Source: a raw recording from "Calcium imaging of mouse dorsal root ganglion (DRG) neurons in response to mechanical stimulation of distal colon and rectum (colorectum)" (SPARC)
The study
The authors image whole mouse dorsal root ganglia (DRG), T12 to S1, kept alive ex vivo and still connected to the colorectum, to find which sensory neurons respond to mechanical and chemical stimuli there.

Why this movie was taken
It is one of many recordings, not chosen for what it shows. It is an S1 ganglion from mouse 20200826 (zymosan group; sex and age not given). VGLUT2 neurons express GCaMP6f (brighter when calcium rises); widefield. The stimulus, read from the file name, is probably graded colorectal distension (15 to 60 mmHg); onset times are not recorded. Only a small share of a ganglion's neurons serve the colon. Left: fluorescence as deposited, reduced in size. Right: the same field aligned, showing each spot's rise over baseline relative to its surroundings (black none, white 8%), lightly smoothed. It hides field-wide changes; focus shifts, movement or debris can light it up, and rings or crescents are probably dust. 175 frames, one in 7 of 1225, so brief events can be missed. No time stamps (complete recordings last about 30 to 35 s); scale unknown.

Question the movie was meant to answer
Do any neurons in this ganglion change their calcium signal during the recording, and if so which, when and for how long?

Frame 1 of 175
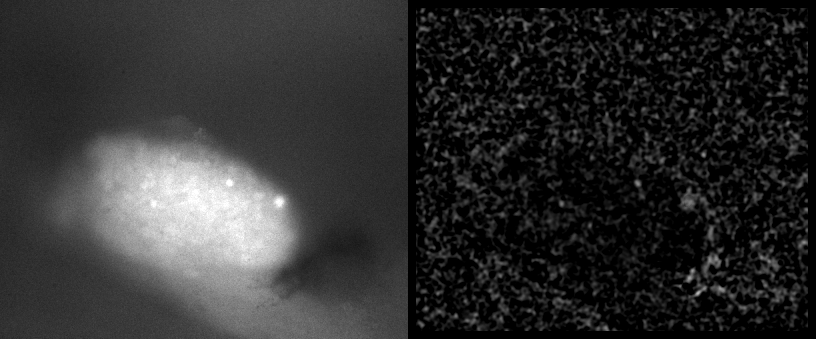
This S1 dorsal root ganglion houses the cell bodies of sensory neurons, each with one axon that splits, one branch running to the periphery (for some, the colon and rectum through the pelvic nerve) and the other to the sacral spinal cord. Stretch of the gut wall opens mechanically gated channels in the endings. If the resulting spikes invade the soma, voltage-gated calcium channels open and GCaMP6f brightens within a fraction of a second, then fades more slowly as calcium is pumped out. Distension, if that is the stimulus, should therefore recruit only a few scattered cells, and zymosan inflammation may have sensitised some of them.

The ganglion now looks essentially at rest: VGLUT2 neurons merge into a diffuse glow, expected when widefield light blurs many layers of cells. A few compact spots stand out, the brightest at the ganglion's margin near the nerve; they are probably somata with high resting calcium, more indicator or a shallow position, since brightness alone does not show firing. The marginal spot and two smaller ones sit only faintly above baseline, which could be slight calcium elevation, or focus or bleaching. The streaks beside the dark material at the nerve end look like movement rather than neurons.

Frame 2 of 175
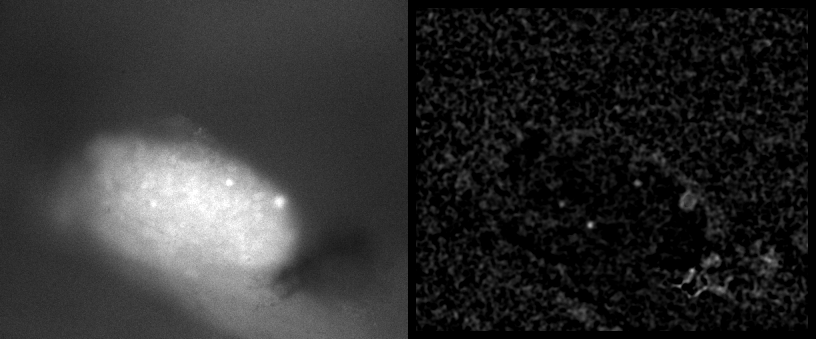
One neuron near the middle of the ganglion has probably begun a calcium rise. A compact, soma-like spot there was barely above baseline in the last frame and is now the clearest point in the ganglion, at several percent over baseline. If this recording lasts the usual 30 to 35 s, the interval is about 0.2 s, fast enough for a spike invading the soma and opening its calcium channels. Raw fluorescence supports it: the cell gains about 4% against its neighbours although the ganglion has not moved. In the same kind of preparation a single action potential usually gives more than 3% (PMC6513768), so one spike could be enough. Whether colonic stretch or spontaneous firing drove it cannot be told, and a single brighter frame still needs a decay to confirm a transient.

The two smaller bright somata remain only slightly above baseline. The marginal one now shows a ring-like outline, which suggests that its light is slightly spread by focus rather than raised by calcium entry. The other neurons show no distinct rise, so there is no broad recruitment.

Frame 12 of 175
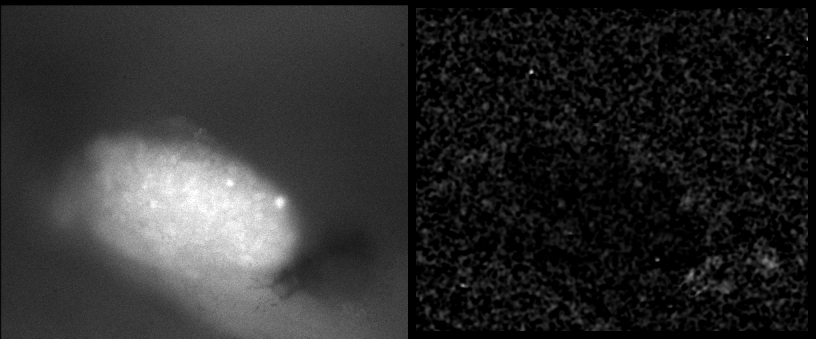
The central neuron's calcium signal falls back to baseline, which gives the earlier rise the decay it lacked. Its soma dims gradually over about half a second, then is lost in the background by roughly one second after its peak, if the recording lasts 30 to 35 s. That suits a single spike or a short burst, with calcium channels closing while pumps and buffers clear the soma; in comparable recordings a spike's GCaMP6f signal returns to baseline in 1 to 2 s (PMC6513768). Sustained firing would have kept it bright.

Most of the fall comes before anything moves. Only as the last of it fades, near frame 7, does the whole ganglion begin a smooth displacement that levels off at about half a soma width by frame 12, so movement cannot explain the rise or most of the decay. The displacement itself may be the distended colon pulling on its nerve, though this is a guess. It also turns the marginal soma's ring into a faint filled patch.

No other neuron is recruited. The new pinpoints are smaller than the somata and some lie outside the ganglion; they mark specks fixed on the camera, past which the tissue has moved.

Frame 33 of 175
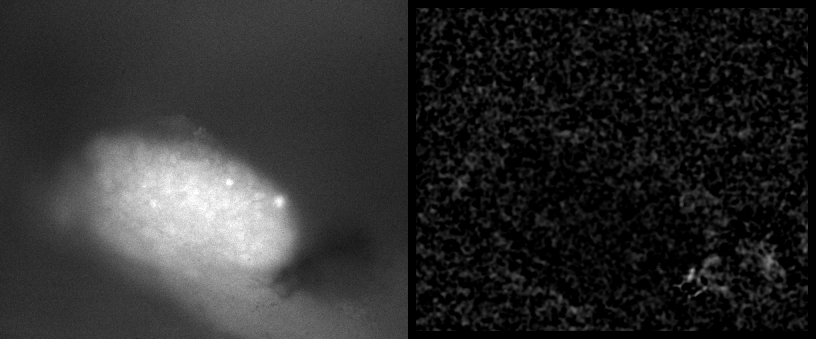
The central neuron probably fires once more in these roughly 4 s (assuming the usual recording length), but weakly. The same soma brightens again for about 0.6 s near frames 22 to 24, by roughly 2%, about half its first rise, and is lost in the next frame or two. The tissue is held still at that time and no other cell does the same, so a small spike-evoked calcium transient is likely, though it stands only modestly above the noise. Two brief, isolated events suit sparse spontaneous firing or a low-rate response, not a sustained discharge.

The ganglion stays displaced for most of the interval, then settles back to its starting position over frames 32 and 33, after about 4.5 to 5 s. The marginal soma holds a faint, filled signal of a few percent while displaced and turns into a broken ring as the tissue returns. Calcium entry would fill the whole soma and leave a fading tail, so a change of focus explains this better, although a small tonic elevation cannot be excluded. The pinpoints vanish at the same return, as fixed camera specks should.

If the pull marks colonic distension, its first step recruits at most this one neuron.

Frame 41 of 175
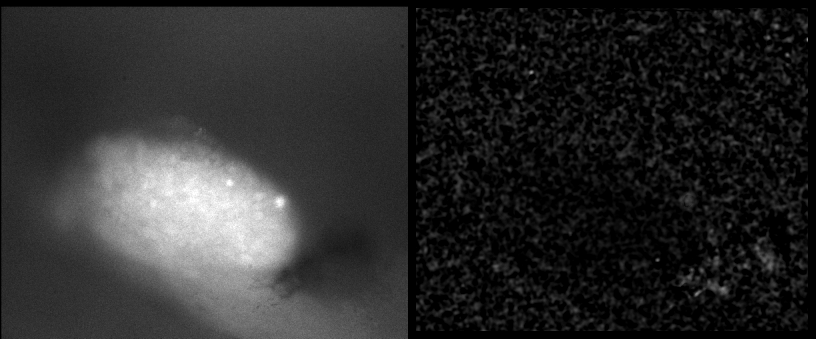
The smaller bright neuron just inside the upper margin, beside the marginal soma, may have had a slight, short calcium rise, but the evidence is weak. A compact spot centred on its soma emerges from the background, is clearest for about half a second (if the recording lasts 30 to 35 s) at only a few percent, then is lost. A few spikes could do this, with calcium entering the soma and then being cleared. However, raw fluorescence shows no obvious brightening, and in such a sharp, bright cell a tiny displacement could mimic so small a rise.

Movement is under way: the nerve-end streaks change shape, then weaken as the tissue shifts at the end. At that shift, the marginal soma's ring gives way to a faint filled spot and the pinpoints reappear, strengthening the case that these are position effects. The central neuron stays silent, and no group of neurons is recruited together.

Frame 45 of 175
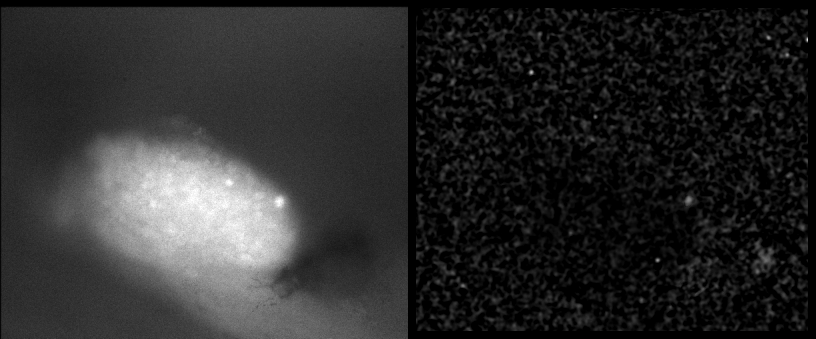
The marginal soma gains a small signal that looks more like refocusing than calcium entry. Over roughly 0.7 s (if the recording lasts 30 to 35 s), its faint patch becomes a compact, filled spot, strengthening to perhaps 3 to 4% above baseline. A filled soma would suit calcium, and low-rate firing could build it up as each spike adds calcium before the last is cleared.

However, the rise follows at once on a second displacement of the whole ganglion, by about three quarters of a soma width. In raw fluorescence the cell's centre brightens while the dim halo around it slightly weakens, so light is mainly being gathered into a sharper image. Calcium entering a widefield-imaged soma would brighten its halo too. The nerve-end streaks fade over the same interval as the dark strands there regain contrast, which is the same change of focus. A decay while the tissue is still held would argue for calcium.

The central neuron and the smaller bright one beside the margin stay silent, so even if the marginal cell is active, it is active alone.

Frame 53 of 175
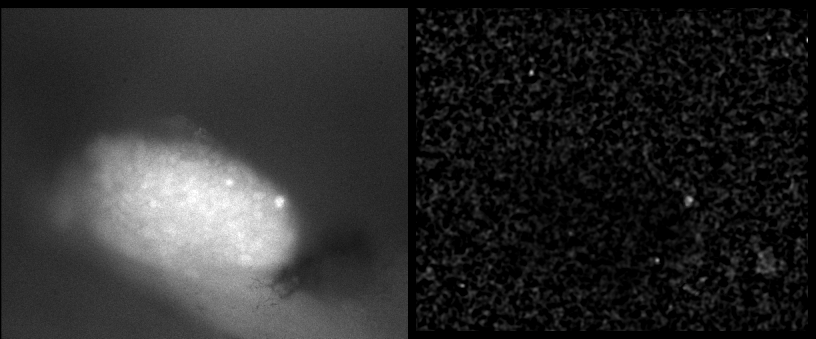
The marginal soma holds its small signal instead of clearing it. It stays compact and filled at roughly 4% over baseline for about 1.5 s (if the recording lasts 30 to 35 s), with little further rise and no decay. If this is calcium, a single burst cannot explain it, because the central neuron's rise was gone within about a second. Spikes would have to keep arriving, so that entry through calcium channels balances extrusion, as in a slowly adapting afferent during maintained stretch or a sensitised cell firing spontaneously.

A lasting change in focus gives the same plateau and fits better. The ganglion is held at its new position throughout, and in raw fluorescence the soma's centre stays brighter than at rest while its halo keeps weakening, so the cell looks sharper rather than fuller of light. The steady pinpoints show only that the tissue stays displaced, not that it has not moved. Tonic activity therefore remains possible but is not needed.

The central neuron and the smaller bright one stay silent, and no others join.

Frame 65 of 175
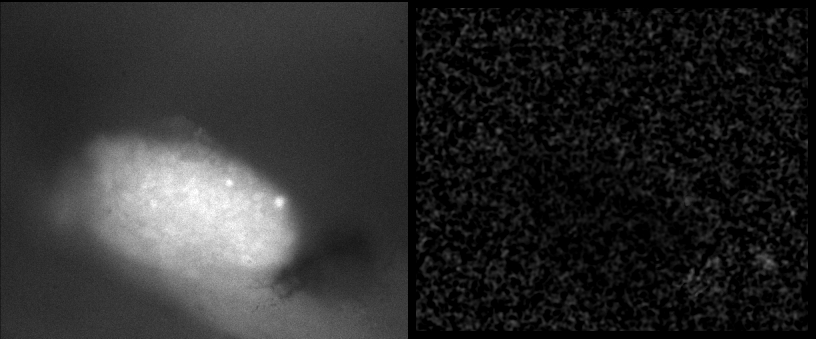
The marginal soma's plateau now ends so abruptly that it looks like a position effect rather than tonic calcium entry. The signal stays compact and filled, still a few percent over baseline, for about another 2 s (if the recording lasts 30 to 35 s), then is almost gone within roughly 0.4 s. The pinpoints vanish at the same moment as the image position shifts, while the soma remains bright in raw fluorescence.

If firing had stopped, a soma calcium load built up over several seconds would probably be cleared gradually by pumps and mitochondria, leaving a visible tail. An abrupt halt in a cell with fast clearance could still fit, but it would have to coincide with the shift. The earlier suggestion of a slowly adapting or sensitised discharge therefore loses support.

The central neuron and the smaller bright one remain silent, and no other neuron responds, so there is still no sign of recruitment by gut stretch.

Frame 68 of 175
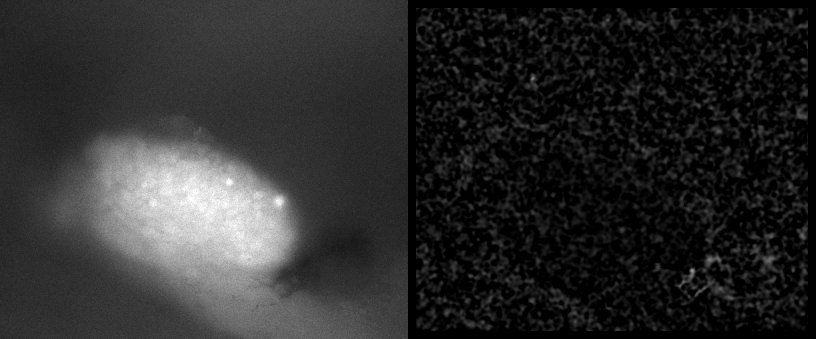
No neuron in the ganglion shows a convincing calcium rise over these roughly 0.6 s (if the recording lasts 30 to 35 s). The marginal soma stays at baseline: its lost signal neither returns nor leaves a fading tail, although the cell remains bright in raw fluorescence. Its brightness is therefore mostly standing GCaMP6f fluorescence rather than a new calcium load. This fits a position effect, but the silence alone cannot exclude a discharge that had already stopped and been cleared.

The smaller bright neuron beside it brightens instead, by about 2% in raw fluorescence, as the ganglion completes its return to its starting position. A neighbour gaining as the marginal cell loses suits two cells at different depths moving oppositely through focus, and the same neuron showed a faint spot in the last rest period, near frames 36 to 40.

The branching streaks at the nerve end come back with this position too, as the dark strands there lose contrast. The whole preparation has settled back, not just the tissue around the strands. The central neuron stays silent.

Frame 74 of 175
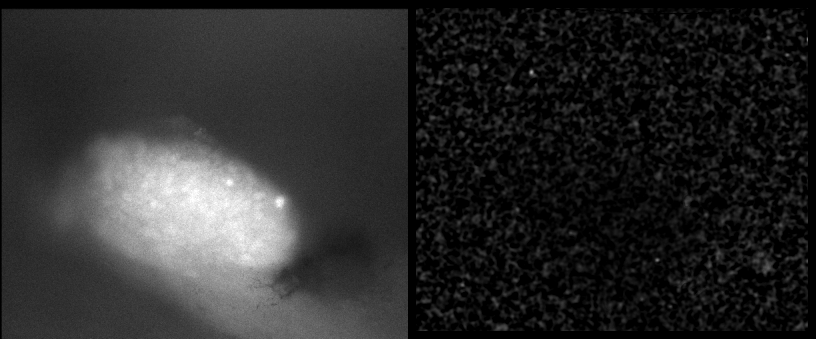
The ganglion's neurons show no calcium rise that stands clear of the background for this further second or so (if the recording lasts 30 to 35 s). What changes is the tissue's position, and probably its focus. The nerve-end streaks persist for most of the interval, then disappear over about 0.3 s as the whole preparation shifts by nearly a soma width, its third and largest displacement so far, while the dark strands there look crisper in raw fluorescence.

The marginal soma takes part in that change: its rounded blur becomes a sharper, slightly lobed shape, with only a faint broken ring and then a trace of signal over baseline. Calcium entry would brighten the cell without reshaping it, so this strengthens the case that its earlier plateau came from position or focus. The lobes could mean two adjoining cells, but that is a guess.

The smaller bright neuron keeps its slight brightening until the shift and loses it there, again opposite to the marginal cell. Pinpoints return, including one over the ganglion's lower edge that is a camera speck's trace, too small for a soma. The central neuron stays silent.

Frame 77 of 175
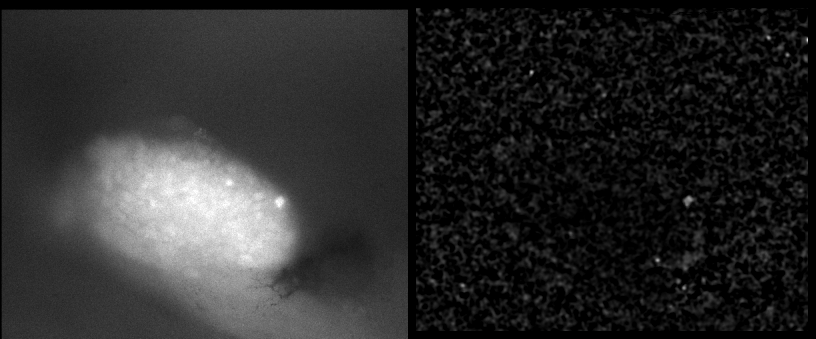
The marginal soma regains its signal, and settling into a new focus explains most of it, although some calcium entry cannot be excluded. From a bare trace it becomes a filled spot within about 0.2 s (if the recording lasts 30 to 35 s), then strengthens more slowly over the next 0.4 s to perhaps 4 to 5% over baseline. A fast onset followed by slower build-up would suit a burst of spikes, with calcium channels opening faster than pumps can clear the load.

However, the rise comes directly after the ganglion's third displacement, just as it did after the second. In raw fluorescence the soma's centre again brightens while its halo shrinks, as in an image coming into focus, and new specks appear among the dark strands as they sharpen. The pinpoints stay lit because the tissue is being held at its new position. A gradual decay while it is still held would favour calcium.

The central neuron and the smaller bright one show no rise, so no wider recruitment is seen.

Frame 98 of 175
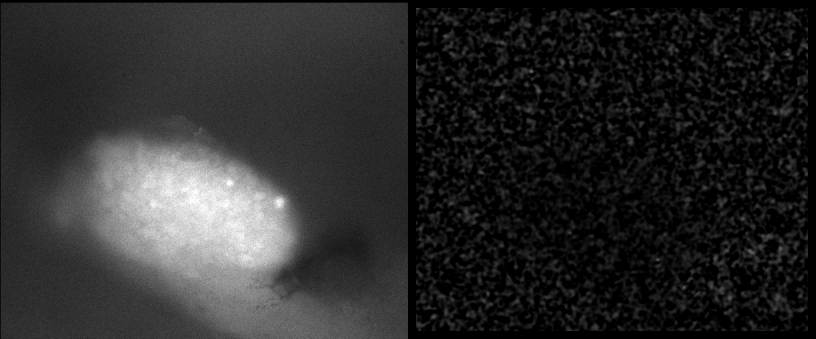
The marginal soma's signal now looks mostly like a change of position and focus, not firing. It stays compact and filled for about 3 s (if the recording lasts 30 to 35 s), strengthening slowly to perhaps 5 to 6% over baseline, then is lost within about half a second. The pinpoints and nerve-end streaks vanish with it as the image shifts, and in raw fluorescence both the soma and the dark strands turn softer. Calcium clearance in one cell would not blur its surroundings.

This plateau, like the earlier one, ends at a shift without a fading tail, so the burst suggested in the last note loses support. The slow strengthening could still hide some calcium entry, but gradual focus drift explains it too. The attached colon or the bath flow may be tugging on the ganglion, though this is a guess.

The central neuron and the smaller bright one stay silent, and no others join, so recruitment by gut stretch remains unseen.

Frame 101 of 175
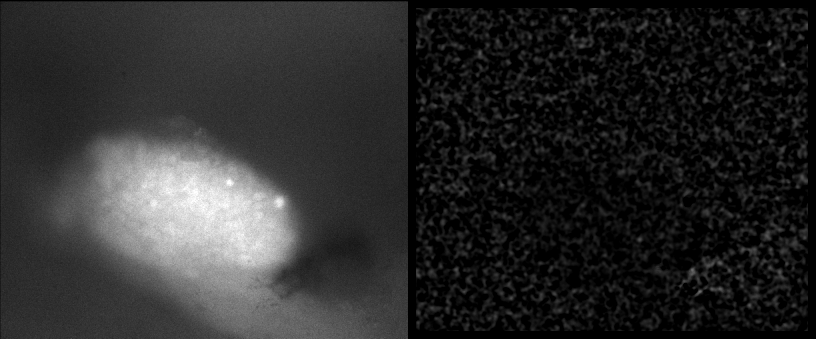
The ganglion's neurons stay quiet for this roughly 0.6 s (if the recording lasts 30 to 35 s). The marginal soma remains at baseline, with no returning signal or fading tail, and the central neuron is also silent. The branching streaks at the nerve end come back within one or two frames as the preparation settles into its starting position.

The same return was seen near frames 33 and 65. The ganglion has now been displaced three times, about every 6 s, each time for 4.5 to 5 s and farther than before: roughly half, three quarters and one soma width. Bath flow or spontaneous colonic contractions would hardly produce such regular, growing steps. In a published version of this preparation, computer-controlled distension rises through 15, 30, 45 and 60 mmHg in 5 s steps (PMC6513768), so the colon being distended and pulling on its nerve is the likeliest cause, though no pressure record confirms it. The marginal soma's signal has followed those pulls, which favours focus over firing. The central neuron's first rise came before any pull and its smaller one while the tissue was held still, so brief firing remains probable there.

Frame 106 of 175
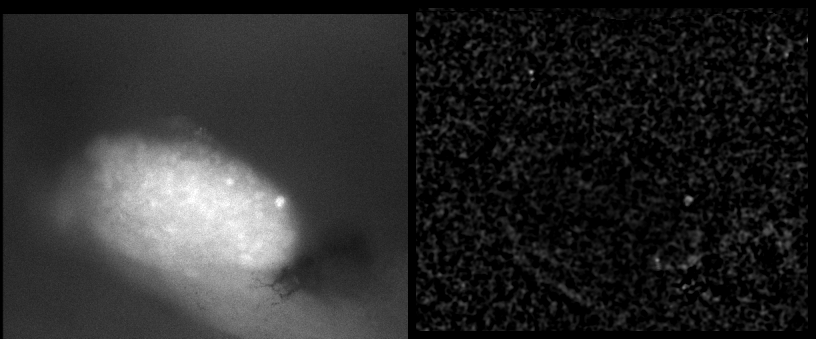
The marginal soma lights up again, but the whole preparation moves at the same moment, so a change of position or focus is the likelier cause than firing. For about 0.8 s (if the recording lasts 30 to 35 s) this cell shows at most a faint partial rim. It then becomes a compact, filled spot within one frame, as the ganglion jumps by about one and a half soma widths, its largest displacement so far, the strands at the nerve end turn crisper and a faint line appears along the ganglion's lower margin. Spikes could fill a soma that fast, but calcium entry in one cell would not sharpen its surroundings.

The same refocusing came near frames 41 and 74, so this return fits the roughly 6 s displacement cycle. Firing triggered by each pull on the nerve or colon remains possible but untested.

The smaller bright neuron gains about 3% in raw fluorescence just before the jump and loses it as the jump comes, the reverse of the marginal cell, as expected of a cell at another depth. The new spot near the ganglion's lower edge is a camera speck's trace. The central neuron stays silent, so no recruitment is evident.

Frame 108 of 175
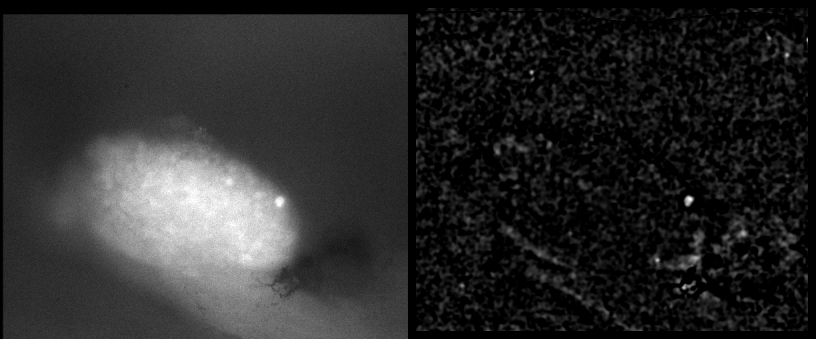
The marginal soma now reaches its strongest signal so far, and although calcium entry may add to it, most of the change looks like focus. Over roughly 0.4 s (if the recording lasts 30 to 35 s), the cell climbs from a few percent over baseline to near the 8% limit, steeply at first and then more slowly, and fills throughout. A burst of spikes loading the soma faster than pumps clear it would look like this, and pull on the nerve or colon could trigger one.

In raw fluorescence, however, the soma's centre brightens while its halo weakens by about a tenth, so light is being concentrated into a sharper image. The smaller bright neuron loses contrast over the same frames, as a cell leaving focus would. Both sides of the ganglion's lower margin, its far upper end and the nerve-end strands strengthen too, which fits a tilt or focus change as the large displacement is held. A fading tail in a still field would favour firing.

The central neuron stays silent; the far-end patches are too diffuse to call neurons.

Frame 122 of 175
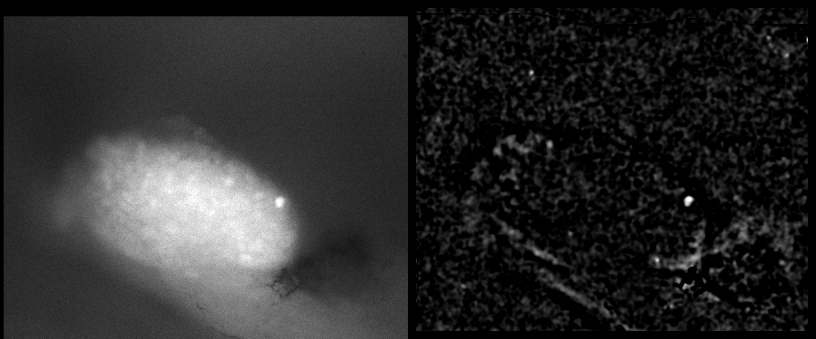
The marginal soma keeps its high signal without any fading tail, so this looks more like a displaced or tilted ganglion than a calcium burst being cleared. The cell stays filled and near the 8% limit for about 2.5 s (if the recording lasts 30 to 35 s), so any further rise would be hidden. Repeated spikes could balance calcium entry against extrusion at this level, and drive from the colon could sustain them.

However, the ganglion's outline strengthens in parallel along its lower margin and at its nerve end, while the smaller bright neuron beside the marginal cell becomes less distinct in raw fluorescence. One neighbour gaining and another blurring suits a slow tilt or focus drift.

At the far upper end, the patches firm up and one becomes a compact, soma-sized spot. A slow calcium rise there is possible, but it grows with the edges around it. The central neuron stays silent, so no convincing recruitment is seen.

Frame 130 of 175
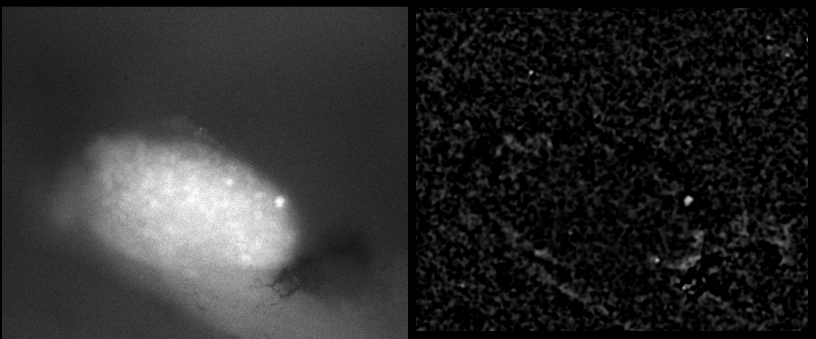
The marginal soma's high signal begins to collapse together with the ganglion's outlines, so displacement explains this better than calcium clearance. The cell stays filled and near the 8% limit for about 1.3 s (if the recording lasts 30 to 35 s), then dims to perhaps 5% in a single step of about 0.2 s. The lower margin, the nerve end and the far-end patches weaken in that same step, as the image shifts. Pumps emptying one soma would not dim tissue edges across the ganglion.

The smaller bright neuron beside it turns crisper in raw fluorescence at that moment, reversing its earlier blurring as a tilt or focus change would. The drop also falls when the roughly 6 s displacement cycle predicts, after frames 33, 65 and 98. The compact far-end spot fades with its surroundings, so a calcium rise there loses support.

Some calcium could still underlie the marginal cell's remaining signal. The central neuron stays silent, and no other soma is recruited.

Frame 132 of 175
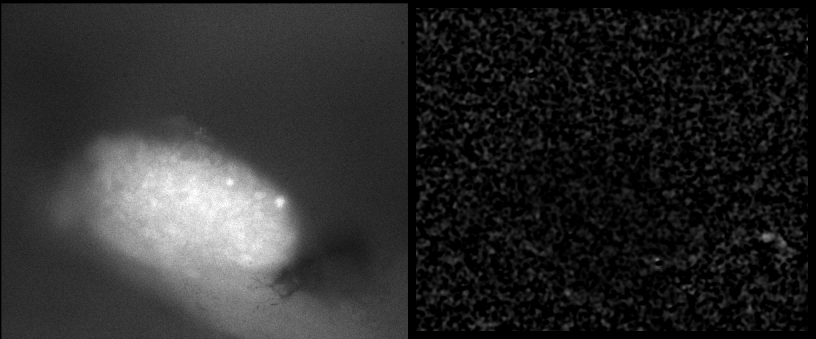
The marginal soma finishes losing its signal, and the ganglion's edges fade with it, so the tissue settling back still explains this better than calcium being pumped out of one cell. Over about 0.4 s (if the recording lasts 30 to 35 s), the cell drops from about 5% over baseline to a weak patch, then into the background, while staying bright in raw fluorescence. The graded fall could on its own pass for GCaMP6f releasing calcium after firing stops. However, the lower margin, the nerve end and the far-end patches disappear over the same frames, and the spot near the ganglion's lower edge becomes a bright and dark pair, as a sideways shift would produce.

A diffuse patch strengthens beyond the nerve end, outside the ganglion beside the dark material, so it is probably moving tissue rather than a neuron. The central neuron and the smaller bright one stay silent, leaving no sign of recruitment.

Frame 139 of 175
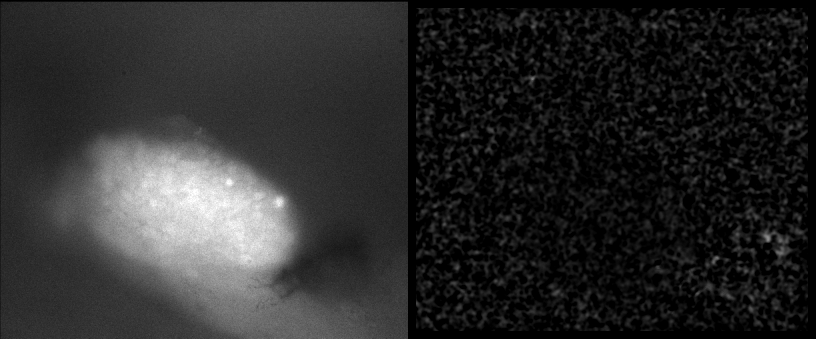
The marginal soma not only stays quiet but probably dips slightly below its baseline. No tail follows its earlier signal, and over the last few tenths of a second (if the recording lasts 30 to 35 s) a soma-sized dark gap opens in the background flicker where the cell sits, while the cell looks a little softer in raw fluorescence. Clearance should bring GCaMP6f back towards resting level rather than below it, so a bright cell moving slightly out of focus fits better. A fall in resting calcium after prolonged activity is possible if the baseline was set while it was active, but nothing here supports that over movement.

Beyond the nerve end, the diffuse patch breaks into changing flecks beside the dark material. They lie outside the ganglion, so they reflect shifting tissue, not neurons. The central neuron and the smaller bright one stay silent, and no other soma joins over these roughly 1.4 s.

